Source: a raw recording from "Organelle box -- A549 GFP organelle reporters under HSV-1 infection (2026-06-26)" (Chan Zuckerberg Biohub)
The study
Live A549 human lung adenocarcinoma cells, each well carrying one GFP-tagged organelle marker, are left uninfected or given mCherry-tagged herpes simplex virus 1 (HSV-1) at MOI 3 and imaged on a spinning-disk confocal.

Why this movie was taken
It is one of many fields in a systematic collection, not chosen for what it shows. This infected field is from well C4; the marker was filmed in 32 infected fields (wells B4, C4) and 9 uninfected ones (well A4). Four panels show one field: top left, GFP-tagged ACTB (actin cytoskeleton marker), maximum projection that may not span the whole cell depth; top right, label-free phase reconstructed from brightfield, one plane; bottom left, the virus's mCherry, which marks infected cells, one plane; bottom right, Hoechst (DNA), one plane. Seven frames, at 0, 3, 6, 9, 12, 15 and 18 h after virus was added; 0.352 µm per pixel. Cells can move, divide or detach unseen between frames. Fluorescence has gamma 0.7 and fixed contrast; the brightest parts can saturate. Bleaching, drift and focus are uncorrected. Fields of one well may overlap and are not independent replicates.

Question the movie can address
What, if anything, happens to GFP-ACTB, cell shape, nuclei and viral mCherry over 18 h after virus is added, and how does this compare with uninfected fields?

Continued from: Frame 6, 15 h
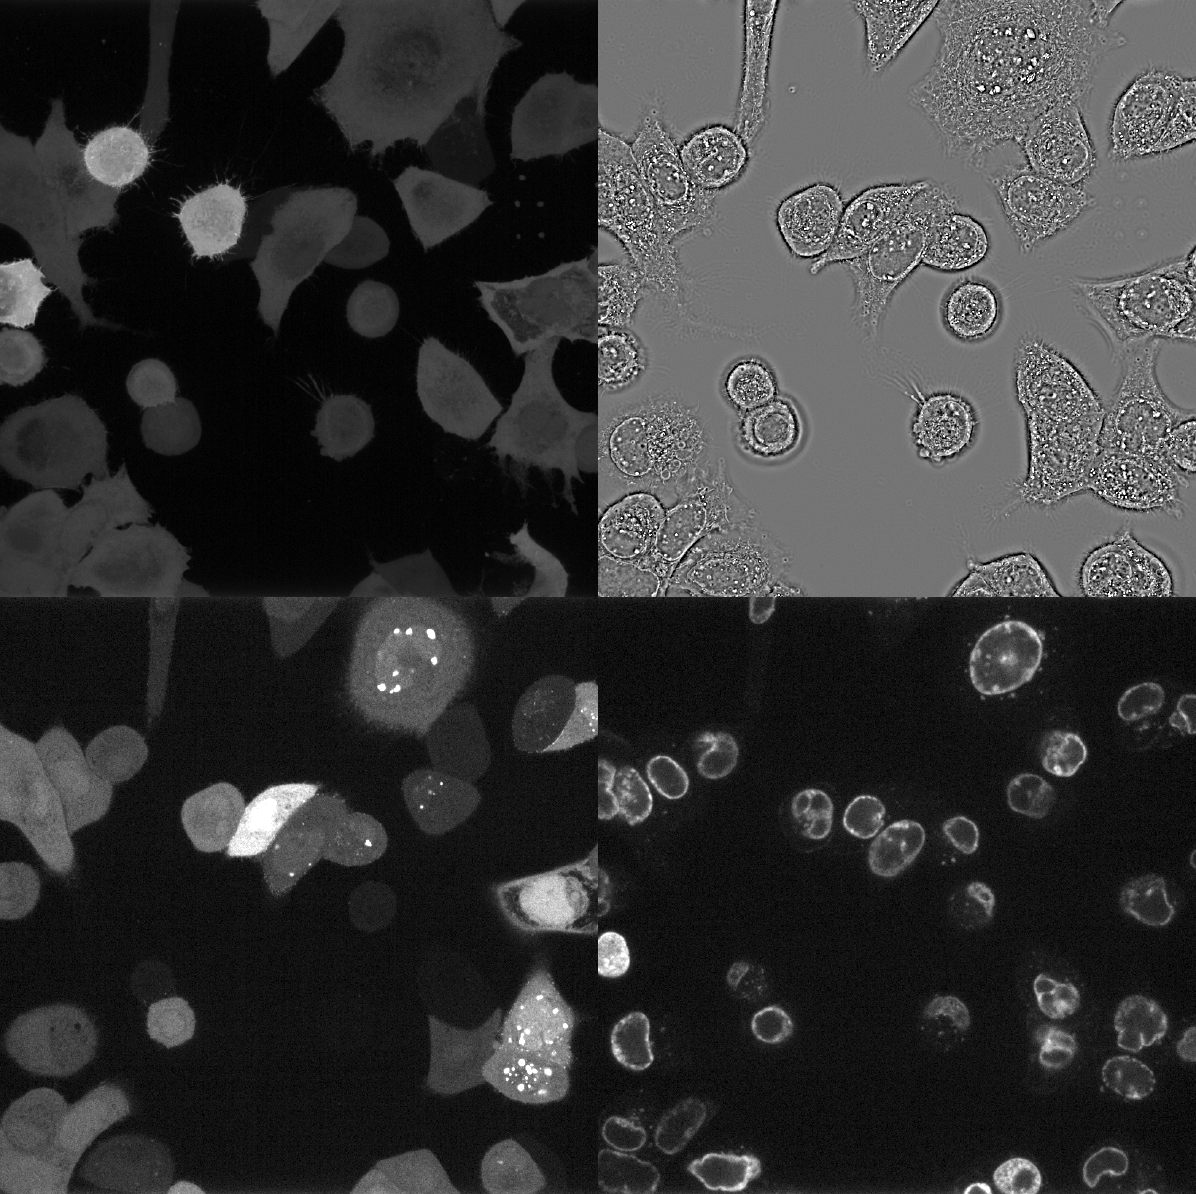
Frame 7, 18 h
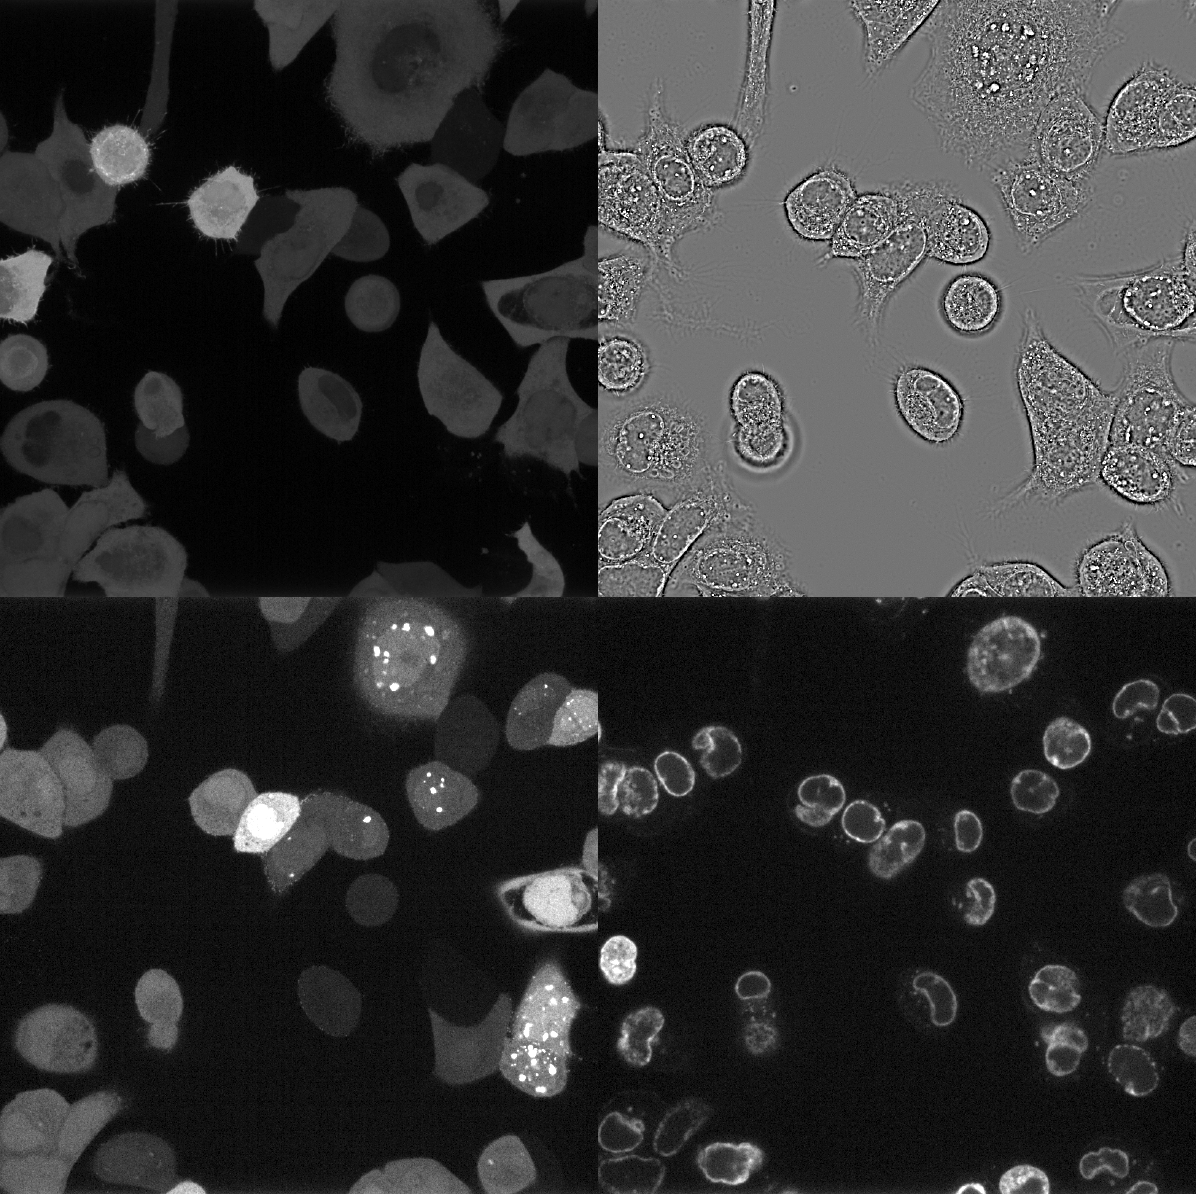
HSV-1 expression now becomes clear in one of the last apparently negative cells, while the field as a whole levels off. The central cell that collapsed by 15 h has relaxed into a smooth, only slightly larger oval with faint, diffuse mCherry, and its mottled nucleus has become a kidney-shaped Hoechst rim. It was therefore probably already infected below detection, so its earlier negative readings cannot be counted as uninfected behaviour. A round cell at the left edge, contracted since 6 h, still has no detectable mCherry and keeps a filled, textured nucleus, so rounding need not be followed by detectable viral expression.

Many early expressers, including the top cell and the trio's right and middle cells, change little from 15 h, whereas the late polygonal cell more than doubles its signal and its foci brighten. Different foci-rich and diffuse patterns persist, suggesting infection stage varies between cells. The right-edge cell keeps its clear zone around a bright nucleus.

GFP-ACTB remains mostly diffuse. One bright round cell becomes polygonal again while the other stays round. In the touching lower-left pair, the partner that was faint at 15 h now matches its neighbour in mCherry. Rapid expression or mixing could explain this, but GFP-ACTB stays unequal, favouring overlap or contact over complete fusion. Infection is widespread without obvious lysis, whereas uninfected fields remain spread, textured and still dividing.

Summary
HSV-1 delivers its DNA to the nucleus, where viral expression and replication reorganise the host cell. Meanwhile, A549 cells balance actomyosin contraction against adhesion to stay spread. At 0 h cells were mostly flat, GFP-ACTB was largely diffuse, chromatin was textured and mCherry was absent even in the brightest GFP cells, which argues against GFP bleed-through. By 3 h many cells had contracted, some leaving retraction fibres, before the reporter was detectable; cell cover fell from 84% of the field to 72% at 3 h and 59% at 6 h, then held. mCherry appeared faintly at 6 h, already as nuclear foci in one cell, rose about sevenfold by 9 h and levelled off by 15–18 h. Expression was staggered: the central cell became clearly positive only at 18 h, and one round cell at the left edge never did. Hoechst signal moved into nuclear rims from 6 h, probably because of expanding viral replication compartments, as in other HSV-1 work [PMC6832731]. Individual cells rounded and respread repeatedly, including positive ones, so actin-based shape control persisted. I saw no obvious lysis, though loss of cells between frames cannot be excluded.

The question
With uninfected fields, this movie now answers much of it. Three uninfected fields (one well, A4) stayed spread and gained cover, from 58–64% to 87–89%, kept textured nuclei, showed mitoses and had no mCherry. This field and two other infected fields (wells B4 and C4) all contracted by 3–6 h, developed nuclear rims and became mCherry-positive. In this field the nuclear centre-to-edge Hoechst ratio fell from about 1.4 to 0.7; uninfected values stayed at 1.3–1.9. Early contraction therefore goes with the infected wells, although cell by cell it matches mCherry poorly, and inoculum effects or the denser starting layers of infected fields are not separated from viral genes. GFP-ACTB stayed mainly diffuse, with rims, bundles and retraction fibres in some cells. Its exclusion from the nuclear area weakened (nucleus-to-surround ratio about 0.7 to 1.0; uninfected 0.5–0.8), but rounded cells stack cytoplasm over the nucleus in a projection, so nuclear entry of actin is not shown. GFP-ACTB brightness fell 27–31% in infected and 11–18% in uninfected fields; reduced host expression, bleaching and shape are not separable. HSV-1 is reported to lose filamentous actin late through its US3 kinase [PMC13431605], but GFP-ACTB does not separate filaments from monomer here.

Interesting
1. Hoechst rims form in cells with very faint mCherry: a round cell beside the bright pair at 6 h, and the central cell at 18 h. The first was clearly positive by 9 h. Chromatin displacement may therefore reveal infection before this reporter does. Moderate confidence; stain ICP4 or ICP8 and label viral DNA. No such rims appeared in uninfected fields.

2. mCherry patterns differ: the top cell keeps discrete nuclear foci from 9 to 18 h, many against the Hoechst rim, whereas the left trio cell goes from foci to a filled nucleus by 12 h, where saturation could hide foci. These could be replication stages or different infection outcomes. The difference is clear, its cause uncertain; image more often at lower exposure, identify the fusion protein, and test a viral polymerase inhibitor.

3. In the right-edge cell at 15–18 h, the bright mCherry oval largely coincides with the Hoechst nucleus, and the darker zone around it also lacks GFP-ACTB. One spread cell can be followed there from 6 h, so vacuolation or perinuclear swelling is more likely than one cell inside another. Moderate confidence; a z-stack with membrane and lamin labels would test it.

4. The dumbbell at 9 h began as two nuclei linked by a Hoechst thread at 3 h, before detectable mCherry, so it is probably a chromatin bridge from an earlier division and should not be counted as viral fusion. Denser time-lapse with a membrane label would settle whether the pair merged by 12 h.

